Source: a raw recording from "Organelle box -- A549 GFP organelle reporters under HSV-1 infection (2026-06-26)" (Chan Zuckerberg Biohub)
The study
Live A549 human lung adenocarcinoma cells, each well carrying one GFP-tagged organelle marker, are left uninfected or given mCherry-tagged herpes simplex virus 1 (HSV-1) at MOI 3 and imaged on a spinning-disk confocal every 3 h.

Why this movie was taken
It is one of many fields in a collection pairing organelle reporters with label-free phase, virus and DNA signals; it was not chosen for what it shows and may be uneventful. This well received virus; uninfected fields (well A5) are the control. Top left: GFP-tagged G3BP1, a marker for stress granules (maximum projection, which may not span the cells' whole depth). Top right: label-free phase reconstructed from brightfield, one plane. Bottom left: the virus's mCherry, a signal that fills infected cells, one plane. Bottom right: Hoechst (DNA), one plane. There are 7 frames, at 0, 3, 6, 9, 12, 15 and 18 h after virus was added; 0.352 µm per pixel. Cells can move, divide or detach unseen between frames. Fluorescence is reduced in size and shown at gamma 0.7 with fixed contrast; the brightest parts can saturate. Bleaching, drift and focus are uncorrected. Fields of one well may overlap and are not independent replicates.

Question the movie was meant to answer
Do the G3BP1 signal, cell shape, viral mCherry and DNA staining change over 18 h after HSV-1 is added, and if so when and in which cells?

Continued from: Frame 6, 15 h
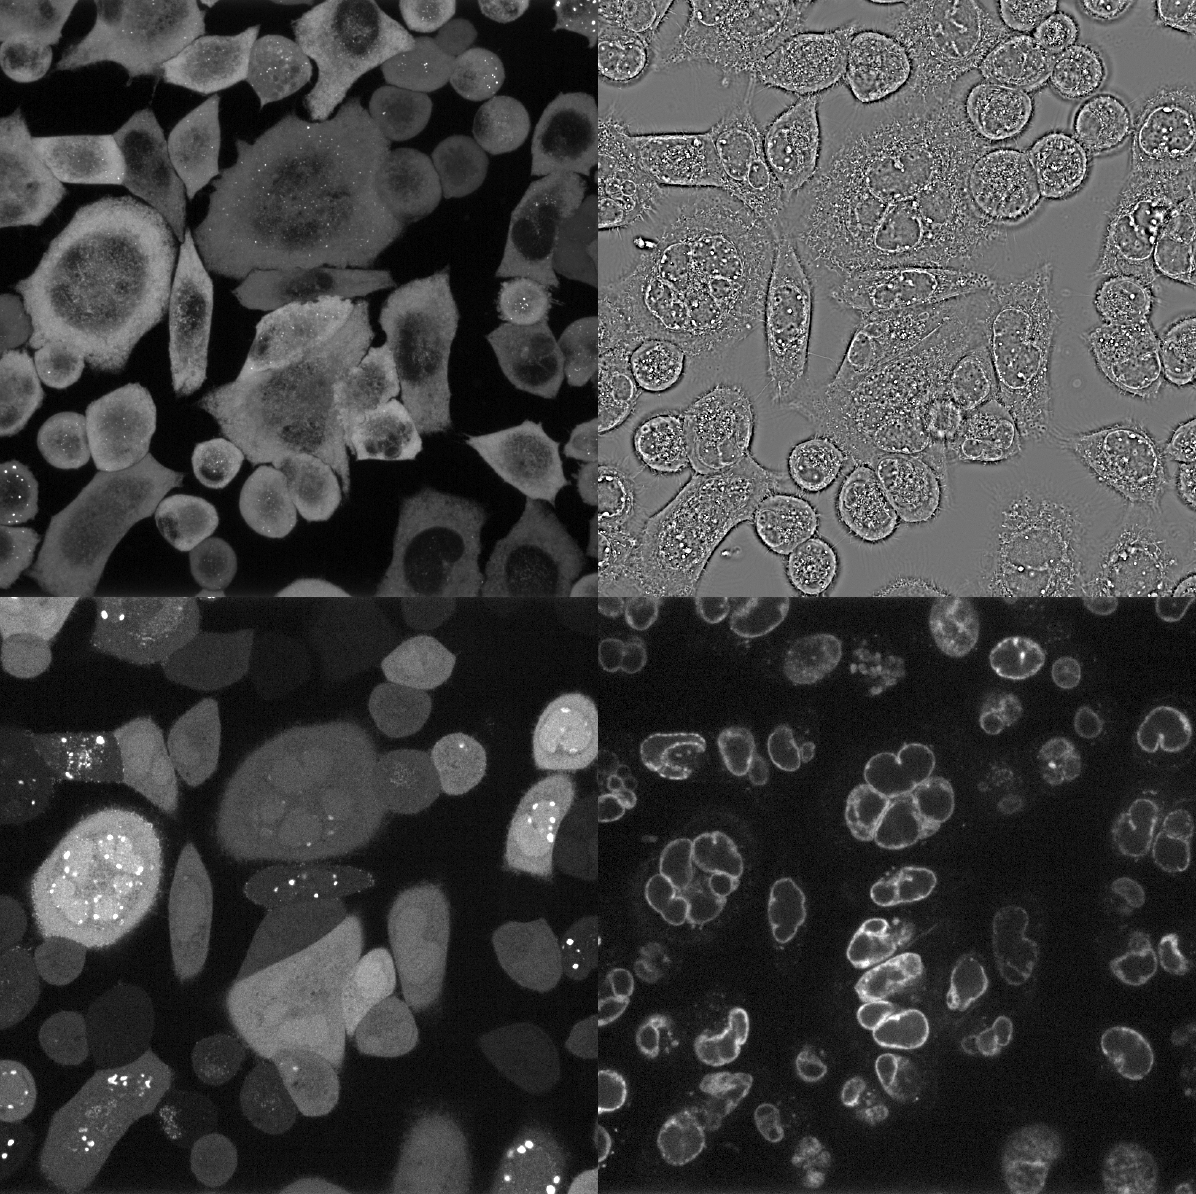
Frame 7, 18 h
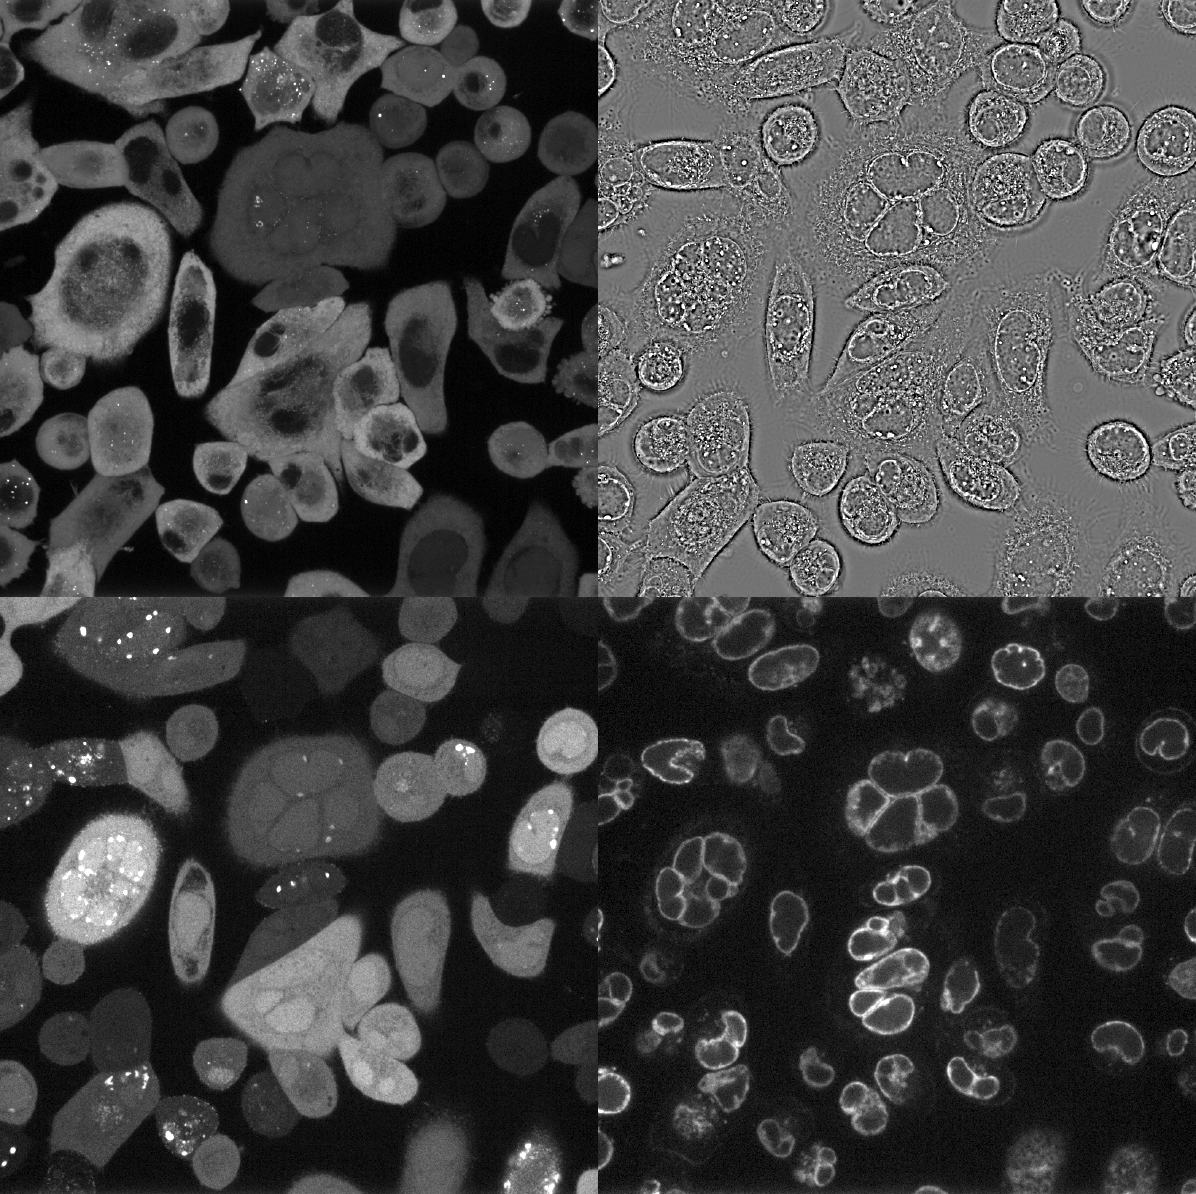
Late HSV-1 infection advances mainly inside nuclei. In the central multinucleate cell the lobes press together and turn smooth in phase, with mCherry inside and Hoechst confined to rims, as expected if replication compartments have displaced most chromatin. About half of measurable nuclei are now DNA-rimmed, against almost none in uninfected fields. mCherry also strengthens in the nuclei of the spindle cell and the cluster below, and intense puncta multiply in several cells.

The central cell loses about 30% of its cytoplasmic G3BP1 while the signal over its lobes stays level, so they nearly match because the cytoplasm dims, not because G3BP1 enters. Many mCherry-positive cells, including the spindle, show darker nuclei. Across the field G3BP1 is about 40% below its 0 h level but nearly steady in uninfected fields, so bleaching is not enough; viral host shutoff may limit replacement of the reporter. Most infected cells still lack abundant granules, although an mCherry-positive group carries some.

The nearly mCherry-negative cell with the fragmented nucleus flattens and carries many G3BP1 puncta, which favours micronucleation over apoptosis. The contracted cell blebs again and shows faint mCherry for the first time. Two tapered mCherry-positive cells round up while another elongates. Uninfected cells stay mostly spread and keep dividing, so most of the rounding probably follows virus exposure.

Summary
HSV-1 expresses its genes and replicates in the nucleus while contending with host stress responses. At 0 h, the A549 sheet was nearly confluent, with diffuse cytoplasmic G3BP1, no mCherry and many already lobed nuclei. Cells began retracting by 3 h, and rounding was widespread by 6 h, when viral expression was just detectable in a few cells. Between 3 and 6 h several neighbours apparently fused into the large central multinucleate cell. mCherry covered about 40% of the cell area at 9 h, 70% at 12 h and nearly 90% by 15–18 h, with very uneven timing. From 9 h, DNA increasingly lined the rims of swelling nuclei while mCherry occupied some interiors, consistent with replication compartments displacing chromatin; rimming with nuclear enlargement is known from HSV-1 in other cells (PMC6832731).

G3BP1 puncta, probably stress granules, appeared in a minority of cells at 6–9 h and had mostly dispersed by 12 h, though some persisted or arose later. Diffuse G3BP1 fell by about 40% over the movie. Intense mCherry puncta multiplied from 12 h. Shape stayed mixed, and obvious lysis was not seen.

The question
Yes, all four features change. Cell shape changes first (3–6 h), in many cells before visible mCherry. mCherry is absent at 0–3 h, faint in a few cells at 6 h, and widespread by 12–18 h. DNA-rimmed nuclei rise from almost none at 0–3 h to about a quarter at 9 h and over half by 15–18 h, most clearly in mCherry-positive cells. G3BP1 condenses at 6–9 h, mainly in cells still without mCherry, and stays largely diffuse in strongly positive ones, with a few later exceptions. At least three granule-bearing cells lost their puncta first and showed mCherry 3 h later, so these were probably infected with delay. This fits viral suppression of granules, as known for Us11, ICP34.5 and vhs acting on the PKR pathway (PMC9327678), but does not prove it, because stress may have eased on its own.

Uninfected fields stay spread, fill their gaps, divide, keep G3BP1 nearly steady and rarely show rimmed nuclei. The rounding, rimming and G3BP1 loss therefore go with virus exposure. Those fields started sparser and come from one well, so the size of the effect is less certain.

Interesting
1. The central multinucleate cell appears between 3 and 6 h where separate cells lay, and its lobes then swell and lose central Hoechst together. Fusion would put several nuclei in one cytoplasm and could synchronise infection among them. The merger is fairly secure, its viral cause is not; uninfected cultures also contain some multinucleate cells, present from the start. Faster imaging with membrane and lamin markers, and a fusion-defective virus, would test this.

2. That cell's cytoplasmic G3BP1 drops by about 30% between 15 and 18 h while diffuse mCherry remains, and the whole infected field dims more slowly. Reduced host protein production, protein turnover or partial membrane leakage could contribute; retained mCherry argues against gross rupture. The field-wide fall is secure, its cause uncertain. Total G3BP1 measurements, a dye-exclusion assay and vhs-mutant virus would test this.

3. Intense mCherry puncta appear in dim as well as bright cells, so they do not simply follow expression level, and they do not coincide with G3BP1 puncta more than chance. They could be virion assembly sites, lysosomes or reporter aggregates. Capsid, trans-Golgi and LAMP1 co-labelling, with electron microscopy of the same cells, would identify them.

